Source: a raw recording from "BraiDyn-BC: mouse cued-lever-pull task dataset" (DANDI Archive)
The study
Mice were imaged across the dorsal cortex over 15 sessions while learning to pull a lever with the right forelimb within 1 s of a tone and hold it for water. The collection was made to relate cortex-wide activity to movement and to behavioural change during learning.

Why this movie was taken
It is one of many routine recordings, not chosen for its content. Awake, head-fixed male VG1-GC#85 (VGluT1-Cre::Ai162, 94 days old), training day 3. GCaMP6s in excitatory neurons reports population calcium, not single cells, through the intact skull. Olfactory bulbs at top, visual cortex at bottom, left hemisphere left. Left panel: blue-excited fluorescence. Right panel: blue minus violet dF/F against each pixel's 25th percentile in this clip, -6.5% (black) to +37.2% (white); some blood-flow signal remains on vessels. 199 frames, 0-59.4 s, about 0.3 s each (9 raw frames averaged), so fast events blur. Spatial scale not recorded. Tones (0.2 s): 3.8, 21.4, 26.2, 30.4, 34.7, 46.4, 55.1 s (missed); 50.5 s (pull too short). Lever pulled: 6.1-6.7, 7.4-7.7, 9.8-12.3, 12.7-15.1, 16.0-16.8, 17.3-18.2, 38.5-39.9, 42.5, 50.7-50.9, 51.2 s. No water or detected licks. Load-sensor movement was highest at about 10-18 s.

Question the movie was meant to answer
Does cortical activity change around tones, lever pulls and body movement, and where and when?

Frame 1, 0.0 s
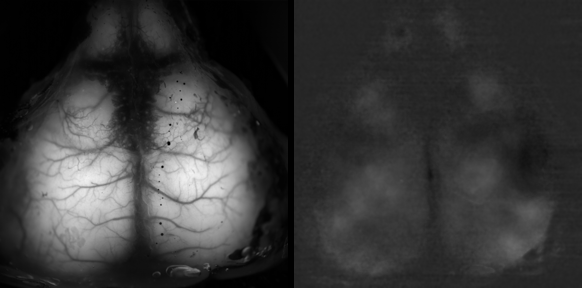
Excitatory neurons across the dorsal cortex of an awake mouse are being read out together through the intact skull. When they fire, calcium enters and GCaMP6s brightens, rising over tenths of a second and decaying more slowly, so each patch sums many cell bodies, dendrites and axons, probably weighted toward the upper layers. Frontal motor areas lie behind the olfactory bulbs, with somatosensory cortex behind and lateral to them and visual cortex at the back. Callosal axons and shared thalamic and neuromodulatory input normally keep the hemispheres partly synchronised. Surface veins drain toward the midline sinus and absorb light, so blood volume can also alter the signal. Baseline is each site's own lower-quartile level in this clip, so below baseline means lower than usual there, not silent or inhibited.

The experiment asks how these areas respond to tones, right forelimb pulls (driven mainly by left motor cortex) and body movement on training day 3, when the tone-pull association is probably still weak.

Before the first tone and pull, with body movement at a tenth of the session average, the cortex is quiet but not silent. Most of it sits near its low baseline, with modest activity in paired frontal patches, in parietal-somatosensory territory on both sides, and most strongly in right posterolateral cortex, probably lateral visual areas. Right lateral somatosensory cortex is slightly below baseline. This patchwork fits spontaneous activity, though small facial movements, which were not recorded, could contribute.

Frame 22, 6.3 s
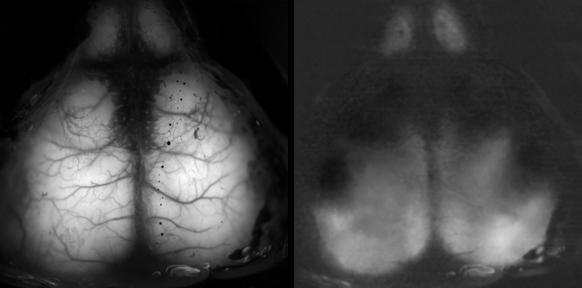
Activity swings from the front and sides of the cortex to its back, nearly mirror-symmetrically. By 1.2 s anterolateral frontal bands are active while lateral somatosensory cortex is low; by 2.1 s those lateral patches, probably whisker or face areas, have become strongly active, and by 3.0 s activity spans frontal and lateral cortex while visual cortex is at its low. Body movement is then only 0.1-0.2 of the session average and the 3.8 s tone has not come, so this is spontaneous or accompanies unrecorded facial movement.

Visual, medial posterior and limb-trunk cortex, flat for the second before the tone, rise within about half a second of it, and at 4.2 s moderate activity covers both hemispheres. By 5.4 s frontal activity has fallen while visual, parietal and medial posterior areas keep rising, strongest at 6.3 s in right posterior cortex. Body movement climbs to the session average over 4-6 s. The posterior rise could therefore reflect the sound, the arousal or movement that followed it, or an ongoing fluctuation; one trial cannot separate these. The olfactory bulbs also go from low to high, perhaps with changed sniffing, though blood flow could contribute.

The first pull has just begun, yet left motor cortex shows no focal rise; GCaMP6s lag could hide a small response.

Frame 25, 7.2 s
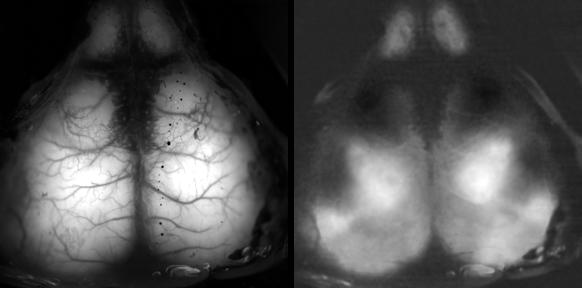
Limb and trunk somatosensory cortex has switched on in both hemispheres during and just after the first pull. Paired parietal patches, faint at 6.3 s, strengthen at every step to 7.2 s. On the right, activity first shows as an anterolateral strip, probably forelimb territory, then becomes strongest farther back and medially, probably hindlimb and trunk. Raw fluorescence rises there too, so this is mostly calcium rather than a correction artefact.

The timing fits touch and proprioceptive input from the pull plus postural adjustment. A right forelimb pull alone should favour the left hemisphere, yet right forelimb cortex runs about 10% dF/F above its left counterpart and the right hindlimb-trunk patch is also stronger, so whole-body movement or shared arousal is more likely. Body movement is three times the session average in this period. Continued rise after the lever's release at 6.7 s may reflect ongoing movement, preparation for the 7.4 s pull, or GCaMP6s lag.

Anterolateral frontal cortex stays low on both sides, so lag explains the missing left motor response less well. Visual cortex does not give way: its right posterior focus holds steady while the far-lateral posterior patches strengthen on both sides, so body-sensory activity is added to the posterior state rather than replacing it.

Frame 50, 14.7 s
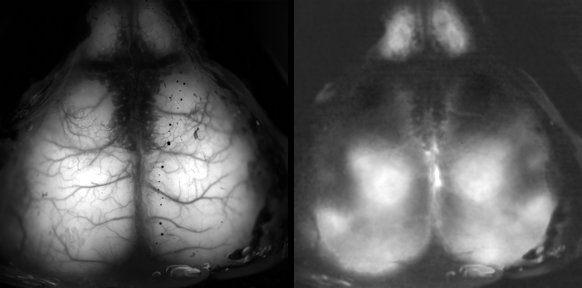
Limb and trunk somatosensory cortex stays engaged through the two long pulls, and its right-sided bias disappears. Activity falls broadly by 9.6 s, just before the third pull, then recovers as sustained pulling and strong body movement begin, about six times the session average. By 10.8 s visual and posterolateral cortex has risen on both sides. These areas ease by 12.3 s, while the paired limb-trunk patches become more distinct, step up at the start of the fourth pull and stay high to 14.7 s.

In the fourth pull the left hindlimb-trunk patch edges past the right by about 2% dF/F, the reverse of 7.2 s, and raw fluorescence agrees. Forelimb cortex does not reverse: the right side is about 13% higher during the third pull and still level with or above the left in the fourth. Sensory feedback from the right forelimb may contribute to the change, but bracing by the trunk and the other limbs probably dominates. Anterolateral frontal cortex still shows no strong motor response.

A midline signal appears during the third pull, halves around its release at 12.3 s and returns within the fourth. It follows the venous sinus and its fringe of vessels, and raw fluorescence there swings just as strongly, so the light change is real. Its vessel shape suggests movement-linked changes in blood volume or slight brain displacement that the correction does not remove, rather than neuronal calcium.

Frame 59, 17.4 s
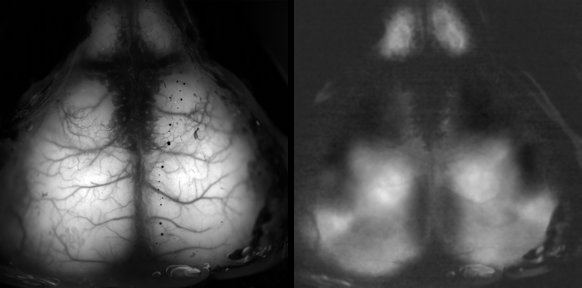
Left forelimb somatosensory cortex catches up with the right, while the hindlimb-trunk response stays high on both sides. The left patch spreads anterolaterally from 15.6 s, rising from about 19 to 32% dF/F by 15.9-16.2 s, around the start of the 16.0 s pull, as expected for feedback from the right forelimb. But the rise starts between pulls, and the right strip, already active throughout the earlier pulls, brightens too and is nearly equal, so lever release, repositioning or bilateral bracing probably contributes. Body movement is at its highest of the clip in 14-16 s. A small left lateral focus, perhaps face or secondary somatosensory cortex, peaks at 16.2 s and is gone by 17.4 s.

Forelimb activity then drops sharply between 16.8 and 17.4 s, leaving weaker hindlimb-trunk cores. Frontal and right lateral somatosensory cortex falls to or below baseline, and medial posterior cortex, probably retrosplenial, dims from about 16.2 s. The pull starting at 17.3 s is too recent to judge, given GCaMP6s lag.

The sinus signal falls by about two thirds by 17.4 s, fitting a transient vascular or displacement effect.

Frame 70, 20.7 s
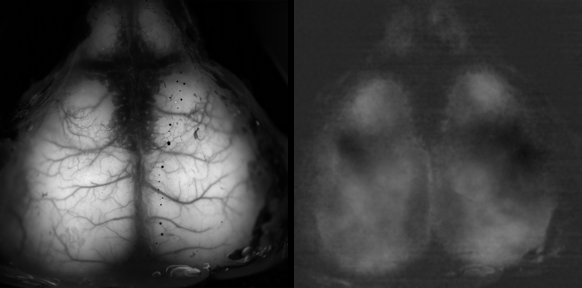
The cortex leaves its movement-related state: limb and trunk somatosensory neurons wind down after the last pull, and frontal cortex then becomes active. The 17.3-18.2 s pull adds little. Both patches stay strong at 18.0 s, with slight anterolateral broadening on the left, and the sinus signal briefly returns. The patches fade gradually to 19.2 s, then fall quickly by 20.1 s, probably as sensory input ends and GCaMP6s decays. Raw fluorescence dims too, supporting a real calcium decline.

The olfactory bulbs drop sharply after 19.5 s, so a shared change in arousal or sniffing is plausible. A below-baseline band spreads from lateral somatosensory toward motor cortex, deepest near 20.1 s. Raw fluorescence in that band stays at or slightly above its baseline, so the dip depends on the blood-flow correction and is weak evidence for reduced firing.

Paired anterolateral frontal patches emerge from 19.5 s and strengthen by 20.7 s. They precede the 21.4 s tone and follow lever release by over a second, so neither tone nor pull readily explains them. The pattern resembles 1.2 s, suggesting a recurring spontaneous state or unrecorded facial movement.

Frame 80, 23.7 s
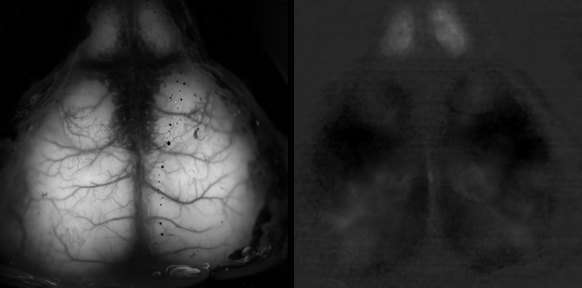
Posterior, limb and trunk cortex activates briefly around the missed 21.4 s tone, then the cortex falls into a low state. Medial posterior cortex starts rising in the 21.3 s frame, whose averaging includes tone onset, and by 21.6 s visual, medial posterior and limb-trunk cortex have stepped up together, reversing a decline. The close timing fits a sound-evoked response. The paired limb-trunk patches peak around 22.2 s, and the right one extends into probable forelimb cortex. Raw fluorescence brightens too, supporting a calcium rise. No lever is pulled, but body movement is near the session average over 20-24 s, so a postural adjustment or startle to the sound, perhaps stronger on the left side of the body, is plausible. The limb-trunk pattern is thus not pull-specific.

Frontal activity fades from its early high, and between 22.8 and 23.7 s both hemispheres drop quickly. Lateral somatosensory and adjacent motor cortex falls below baseline in corrected and raw fluorescence alike, probably through reduced firing.

The olfactory bulbs rise with the cortex to about 13% dF/F at 22.5 s, then fall by about half by 23.7 s but stay above their baseline, so changing arousal or sniffing may be shared only in part.

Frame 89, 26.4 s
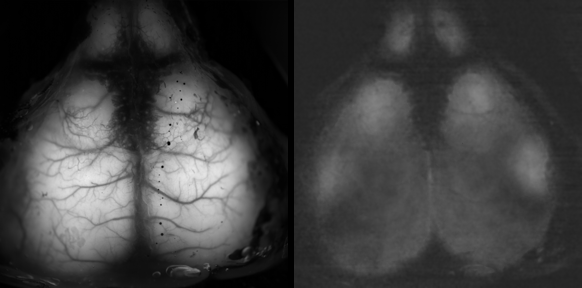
Frontal excitatory neurons lead the cortex out of its low state, followed by lateral somatosensory cortex and then most of both hemispheres. Paired anterolateral frontal patches appear abruptly at 24.0 s while lateral somatosensory cortex is still below baseline. That low lifts by 25.2 s, and by 25.5 s frontal activity has strengthened and spread medially. Lateral patches, probably whisker or face cortex, then rise on both sides, more strongly on the right.

Limb and trunk cortex instead stays relatively low, no pull occurs, and body movement is only a tenth of the session average. This repeats the front-then-lateral order of 1.2-3.0 s, strengthening the case for a recurring state. Unrecorded whisking or facial movement could explain it, with frontal activity perhaps helping to drive movement and lateral activity reflecting sensory return, but a spontaneous wave is also possible.

The frontal-lateral pattern is established before the 26.2 s tone. Visual, medial posterior and limb-trunk cortex, in contrast, has been nearly flat for over a second and first rises at 26.4 s, the first full frame after the tone. This posterior step has the timing and place of the rise near 21.4 s, which makes a sound-evoked or startle contribution plausible.

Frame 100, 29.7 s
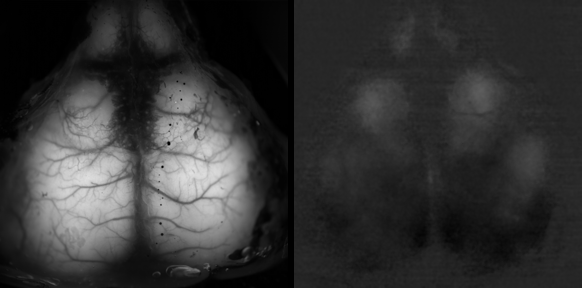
The cortex passes through two short bouts of frontal-lateral activity, and only the first recruits visual cortex. At 27.0 s, anterolateral frontal and lateral somatosensory areas join in an active band on both sides as visual cortex rises. The band fades sharply by 27.6 s while visual cortex stays high until after that, so posterior neurons lag the front.

Visual cortex peaks about 0.5-1.1 s after the missed 26.2 s tone, as it also rose after the 3.8 and 21.4 s tones, so a sound-evoked or arousal response is plausible. In other mice, sounds activate visual cortex largely through the small movements they trigger (PMC9905016). The limb-trunk part differs: here it rises only briefly and slightly, then falls back to or just below baseline with probable forelimb cortex, whereas at 21.4 s it lasted over a second. Body movement is far lower here, 0.2 of the session average, which probably accounts for the difference.

Frontal and lateral areas reactivate from 28.5 s, peak near 29.1 s and fade by 29.7 s, with no tone nearby. This recurrence favours an internal rhythm or unrecorded whisking. Posterior cortex ends below baseline, and the olfactory bulbs decline, so sniffing may be slowing.

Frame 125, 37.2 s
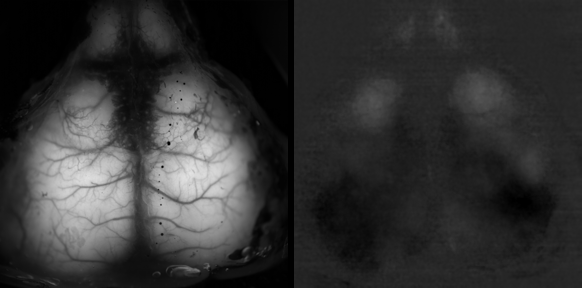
Frontal and lateral excitatory neurons keep cycling between active and low states, with no lever pull and little body movement in this interval. Activity is widespread at 30.9 s, brightest in paired frontal and far-lateral somatosensory patches but including visual cortex. The frontal-lateral part was already active before the missed 30.4 s tone, whereas visual, medial posterior and limb-trunk cortex rises only from the first frame after it. By 32.1 s activity has collapsed, leaving weak frontal patches and a left lateral focus.

The frontal-lateral pattern returns at 33.6 s with posterior cortex below baseline, well before the 34.7 s tone. After that tone the pattern changes: forelimb, limb-trunk, medial posterior and lateral posterior cortex rises at 34.8 s and peaks at 35.1 s while frontal activity is already falling. This repeated posterior step after tones is probably sound-evoked, directly or through a startle or small movement.

By 36.0 s much of both hemispheres is below baseline, most deeply in right lateral cortex, while medial posterior cortex is relatively spared. Raw fluorescence is low too, so reduced firing probably dominates. At 36.6 s frontal and right lateral patches flash up together, dip, and are back at 37.2 s ahead of posterior cortex. This favours a recurring internal state or unrecorded facial movement, though here the front does not clearly lead the lateral areas.

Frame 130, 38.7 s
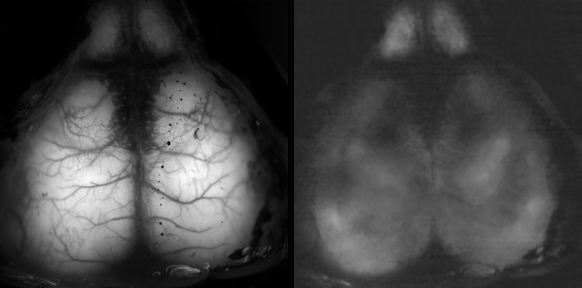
The cortex switches from a frontal state to broad posterior and body-sensory activity as the mouse begins an untriggered pull at 38.5 s, nearly 4 s after the last tone. Anterolateral frontal areas dip at 37.5 s, then strengthen into bilateral bands by 38.1 s, while posterior suppression lifts, beginning with medial cortex and a small right limb-trunk focus at 37.8 s. This could include preparation for the pull, but the same frontal pattern has repeatedly occurred without one.

Around pull onset, at 38.4 s, both hemispheres and the olfactory bulbs rise together, and by 38.7 s visual and posterolateral areas lead as frontal activity fades. Raw fluorescence also brightens posteriorly, supporting a calcium rise. Sudden arousal with sniffing and whole-body movement is a likely cause.

A right forelimb-to-trunk somatosensory strip appears by 38.7 s, clearer than its left counterpart. As in the first pull, this suggests postural or left-limb movement rather than right-forelimb feedback alone.

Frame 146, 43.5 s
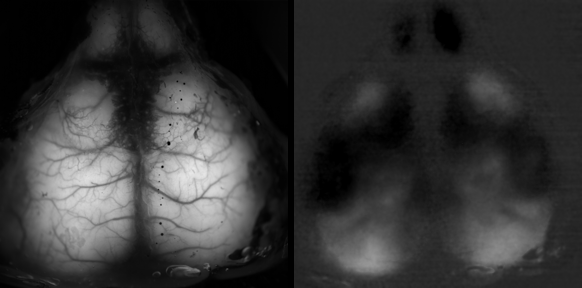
Limb and trunk somatosensory cortex responds strongly to the 38.5-39.9 s pull, in both hemispheres, while anterolateral frontal cortex drops below baseline. The paired patches reach about 25% dF/F by 40.2 s, less than in the vigorous pulls before 18 s, the olfactory bulbs reach their highest of the clip so far, and raw fluorescence brightens over the right patch. The right probable forelimb area is roughly twice as active as the left, so bracing or left-limb movement again probably adds to right-forelimb feedback. Body movement is over twice the session average and no tone occurs here, so the response goes with movement and perhaps arousal and sniffing.

The patches weaken by 41.1 s, about a second after release, as low frontal signal reaches medially into motor cortex; it largely lifts by 42.0 s. Raw fluorescence does not dip at 41.1-41.4 s, so this medial extension may come from blood flow rather than reduced firing. The brief 42.5 s pull coincides with only a small rise in the bulbs and posterior cortex, and no clear left motor response follows.

By 43.5 s the limb-trunk patches and bulbs have fallen sharply, and paired frontal patches emerge, as after the earlier pulls around 20 s. Visual cortex stays active, so this frontal state does not require posterior cortex to be low.

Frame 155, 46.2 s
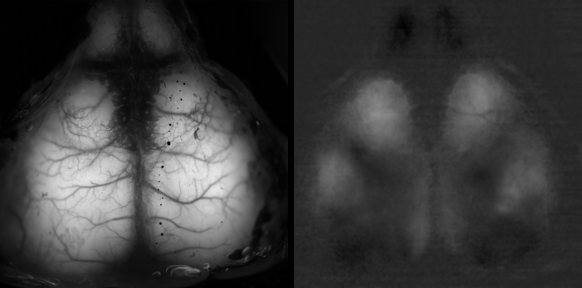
Frontal and lateral excitatory neurons build back into the recurring active state over about 2.5 s, while visual cortex shuts down. The frontal patches begin as anterolateral bands and, from 45.0 s, broaden medially and backward, probably into more of secondary motor cortex, reaching their strongest by 46.2 s. Lateral somatosensory cortex, deeply below baseline at 43.5 s, recovers and then activates, with a left focus by 45.0 s and the right side by 45.3 s. This repeats the front-then-lateral order, without a pull and before the 46.4 s tone, so neither drives it; unrecorded whisking or an internal rhythm remains likely.

Visual activity fades through 45.3 s and drops below baseline by 46.2 s, so posterior suppression can follow the frontal rise rather than trigger it. Paired medial posterior strips, probably retrosplenial cortex, appear at 43.8 s and persist. They flank a darker sinus, unlike the earlier midline signal, which favours neuronal activity.

Limb-trunk cortex stays low, as expected without a pull, and the bulbs recover only partly, perhaps because sniffing stays weak.

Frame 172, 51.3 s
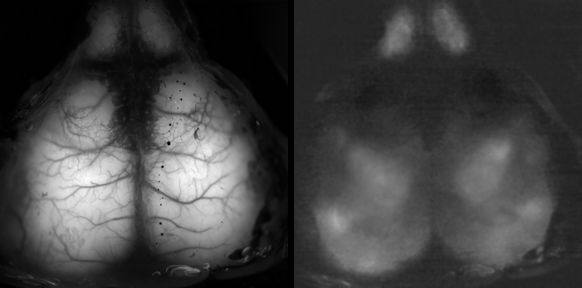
The cortex jumps from a low state to strong body-sensory and visual activity around the 50.5 s tone and the short pulls that follow. At 50.4 s most areas are quiet, with lateral frontal-motor cortex below baseline. At 50.7 s, the first frame after the tone and the one in which the pull begins, visual, medial posterior and limb-trunk cortex step up together with paired medial frontal strips, probably secondary and forelimb motor cortex. The strips are equal on the two sides and fade by 51.3 s; they could carry the motor command or the response to the cue. By 51.3 s the limb-trunk patches, visual and posterolateral cortex and the olfactory bulbs are all active. Raw fluorescence brightens as well, supporting a calcium rise. Tone, arousal and movement overlap too closely to separate, but the limb-trunk pattern fits bracing plus feedback. A focus in probable right forelimb cortex again argues against right-forelimb feedback alone.

The missed 46.4 s tone instead accompanies a modest, diffuse rise from 46.8 to 47.4 s, including visual cortex, as near the earlier missed tones; a sound or arousal contribution gains support. Activity collapses by 48.0 s, then a frontal-lateral bout peaks near 48.6-48.9 s without tone or pull. The bulbs are lowest then, perhaps reflecting reduced sniffing, though blood flow could contribute.

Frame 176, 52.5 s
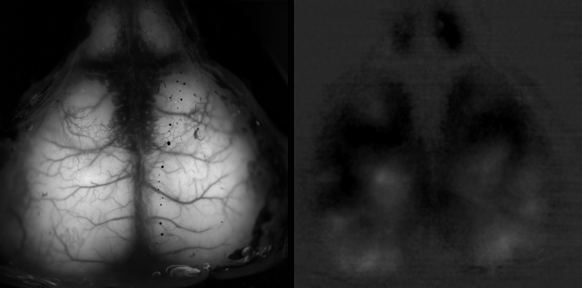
Limb and trunk somatosensory neurons peak on both sides at about 51.6 s, just after the brief 51.2 s pull, and then the whole cortex shuts down. The delay fits sensory feedback plus GCaMP6s lag. Frontal cortex leads the fall: paired anterolateral patches are far below baseline by 51.9 s, with left lateral somatosensory cortex dipping too, while limb-trunk and visual areas stay active. This repeats the frontal suppression seen with the 38.5 s pull and again shows no focal left motor response.

Between 51.9 and 52.5 s the limb-trunk patches fade, leaving a small left core, probably hindlimb or trunk cortex, and weak posterior visual foci. The olfactory bulbs collapse with them to below baseline, so falling arousal and sniffing are plausible. The drop is fast for GCaMP6s decay, so residual blood-flow signal may contribute.

Meanwhile, frontal suppression shifts medially and backward, and the left anterolateral patch begins to lift, possibly starting another frontal recovery.

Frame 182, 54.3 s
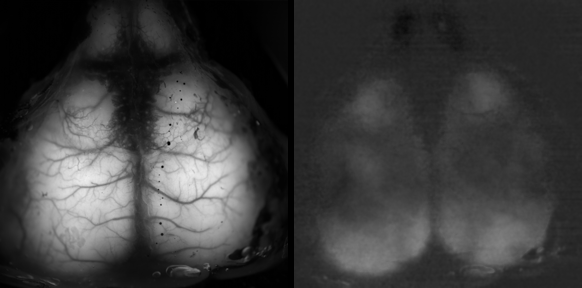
Frontal excitatory neurons lead the cortex out of its post-pull low state, and visual cortex follows with a strong bilateral rise. The suppression moves from frontal-motor cortex into lateral somatosensory cortex by 52.8-53.4 s and largely clears by 54.0 s. Anterolateral frontal patches appear behind it at 53.1 s, nearly vanish at 53.4 s, then return and peak around 54.0 s. That one-frame dip is shared by much of the cortex and is fast for GCaMP6s, so residual blood-flow signal may contribute.

Visual cortex was never fully silent and strengthens gradually from 53.7 s, becoming the most active region by 54.3 s as frontal activity eases. This precedes the 55.1 s tone and involves no pull, so internal dynamics or unrecorded movement is likelier.

The left limb-trunk core fades by 53.7 s, as expected once movement feedback ends, though a faint patch reappears by 54.3 s. The olfactory bulbs stay below baseline throughout, so frontal and visual recovery does not require renewed bulb activity.

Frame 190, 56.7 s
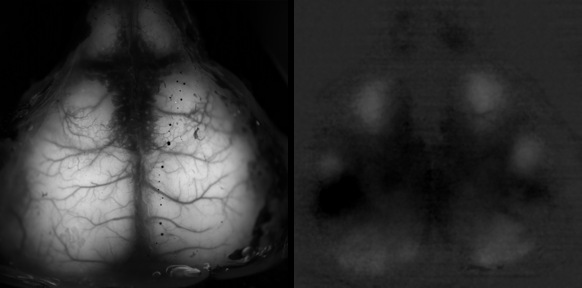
Visual cortex holds its high state for over a second, then the rest of the cortex shuts down around it and a new frontal-lateral bout begins. Visual neurons are already strongly active at 54.6 s, before the missed 55.1 s tone. After the tone, frontal activity fades, while parietal and far-lateral posterior areas rise modestly by 55.5 s and a right posterolateral focus sharpens by 55.8 s. This is the weakest posterior change after any tone so far, perhaps because visual and medial posterior cortex was already high. There is no strong limb-trunk response, as expected without a pull and with little body movement.

The low signal starts in frontal cortex at 55.8 s and covers motor and lateral somatosensory cortex by 56.4 s, sparing visual cortex. Raw fluorescence falls there too, supporting reduced firing. Faint frontal patches are already visible then; by 56.7 s they strengthen and lateral foci join, more strongly on the right, probably whisker or face cortex. This repeats the front-then-lateral order as visual activity fades.

The olfactory bulbs rise and fall within one or two frames here, so blood flow or displacement may contribute, which makes sniffing a less secure reading of the bulb signal.

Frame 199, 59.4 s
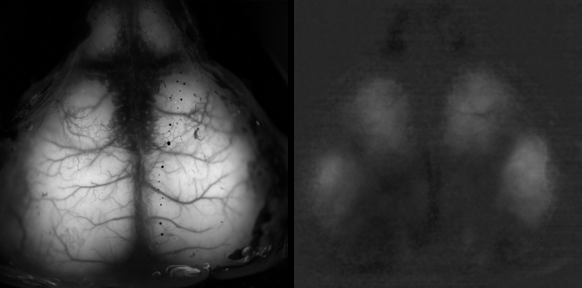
Frontal and lateral excitatory neurons run through two bouts about 2 s apart. At 57.0 s the frontal patches hold while the lateral foci and visual cortex fade and the parietal and lateral somatosensory cortex between them goes deeply below baseline. By 57.6 s both frontal and lateral areas have jumped up together within one frame, with a modest visual rise. Activity collapses by 58.2 s, faster than GCaMP6s decay alone readily explains, so residual blood-flow signal may contribute.

Frontal patches return at 58.5 s. Left lateral cortex leads at 58.8 s, but the right is stronger by 59.4 s. The right had led at 56.7 s, so neither hemisphere consistently starts the lateral response. The frontal patches are present before the lateral ones in both bouts, but their strong phases overlap.

Limb-trunk cortex stays low without a pull and with body movement at a fifth of the session average, and the last tone was over 2 s earlier. Whisking, jaw movement without detected licks, or an internal rhythm could explain the bouts. Across the clip, limb-trunk and posterior activity follows body movement most clearly, a smaller posterior rise follows seven of the eight tones, and this frontal-lateral state recurs without either.

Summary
Excitatory neurons across the dorsal cortex moved between two nearly bilateral states, separated by brief lows. In the body-sensory state, limb and trunk somatosensory cortex was active, usually with visual, medial posterior and posterolateral cortex, while anterolateral frontal cortex was weak or below baseline. This state accompanied pulls at 6.3-7.2 s, persisted through most of the vigorous movement at 10-18 s, and returned at 38.7-41 s and 51-52 s. Its strength tracked recorded body movement closely (rank correlation about 0.9 over 2 s steps). It probably reflects touch and proprioceptive feedback, postural bracing and arousal. It also appeared without a pull near 22.2 s, when body movement was near the session average.

In the other state, paired frontal patches rose, commonly with or followed by lateral somatosensory cortex, probably whisker or face areas. It recurred from 1.2-3.0 s to the end, including 24-29 s, 43.5-46.2 s and 56.4-59.4 s, usually without a pull and with the body nearly still. Visual cortex joined some bouts and was low in others. Unrecorded facial movement or internal rhythms could drive it. The fastest drops may include residual blood-flow signal.

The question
The movie answers this largely. Pulls and body movement go with bilateral limb-trunk somatosensory activity, clearest at 7.2, 14.7-18.0, 39.6-40.2 and 51.3-51.6 s; the 17.4 and 51.3 s frames show it, and it is absent at 37.2 and 59.4 s. Forelimb cortex was stronger on the right during most pulls and only matched by the left near 16 s, and left hindlimb-trunk cortex led by only about 2% dF/F in part of the long pulls. No focal left motor response appeared; medial frontal strips at 50.7 s were equal on both sides. The movie therefore cannot isolate right-forelimb control from whole-body movement. The 42.5 s pull evoked little.

Tones are followed by a smaller rise of about 3-6% dF/F in visual, medial posterior and limb-trunk cortex, with no average frontal rise. It starts within about half a second of seven of the eight tones, including six missed ones, more consistently than expected by chance; the exception is 55.1 s, when posterior cortex was already high. At 50.5 s it overlaps pulling. The same timing from different starting states, as near 26.4, 30.9 and 35.1 s, favours a sound-linked response, but a startle or small movement could carry it, as shown for sounds in visual cortex of other mice (PMC9905016). A clip of this mouse from day 14 shows the same posterior rise, while one from day 1 shows no consistent rise, so learning may shape it; two clips cannot establish that.

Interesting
Frontal activity often precedes lateral somatosensory activity, by 0.6-1.5 s at 0.9-1.8, 24.0-25.5 and 43.5-45.3 s, whereas the two rise together at 36.6, 48.6 and 57.6 s. This could be orofacial motor output followed by sensory return, or an internal wave. I am confident the state recurs, less so that the front always leads. Face video, then silencing frontal cortex, would test this.

Anterolateral frontal cortex falls below baseline while limb-trunk cortex is active, notably at 39-41 s and 51.3-51.9 s. Raw fluorescence also falls at 39.6 and 51.9 s, but not around 41 s or in the long pulls, so only part of it is secure. Orofacial circuits may be quietened during limb movement; in other mice tongue-jaw cortex is briefly suppressed after a cue to delay licking (PMC8285666). Electrical recordings and independent blood-volume measurements would check it.

The olfactory bulbs are often high with limb-trunk activity (17.4 and 51.3 s), yet at 23.7 s they remain above baseline, at about half their peak, as lateral cortex falls below it. Movement-linked sniffing with partly separate control is possible. My confidence is low because changes within single frames suggest blood flow or displacement. Respiration recording and a calcium-insensitive fluorophore control would separate these.

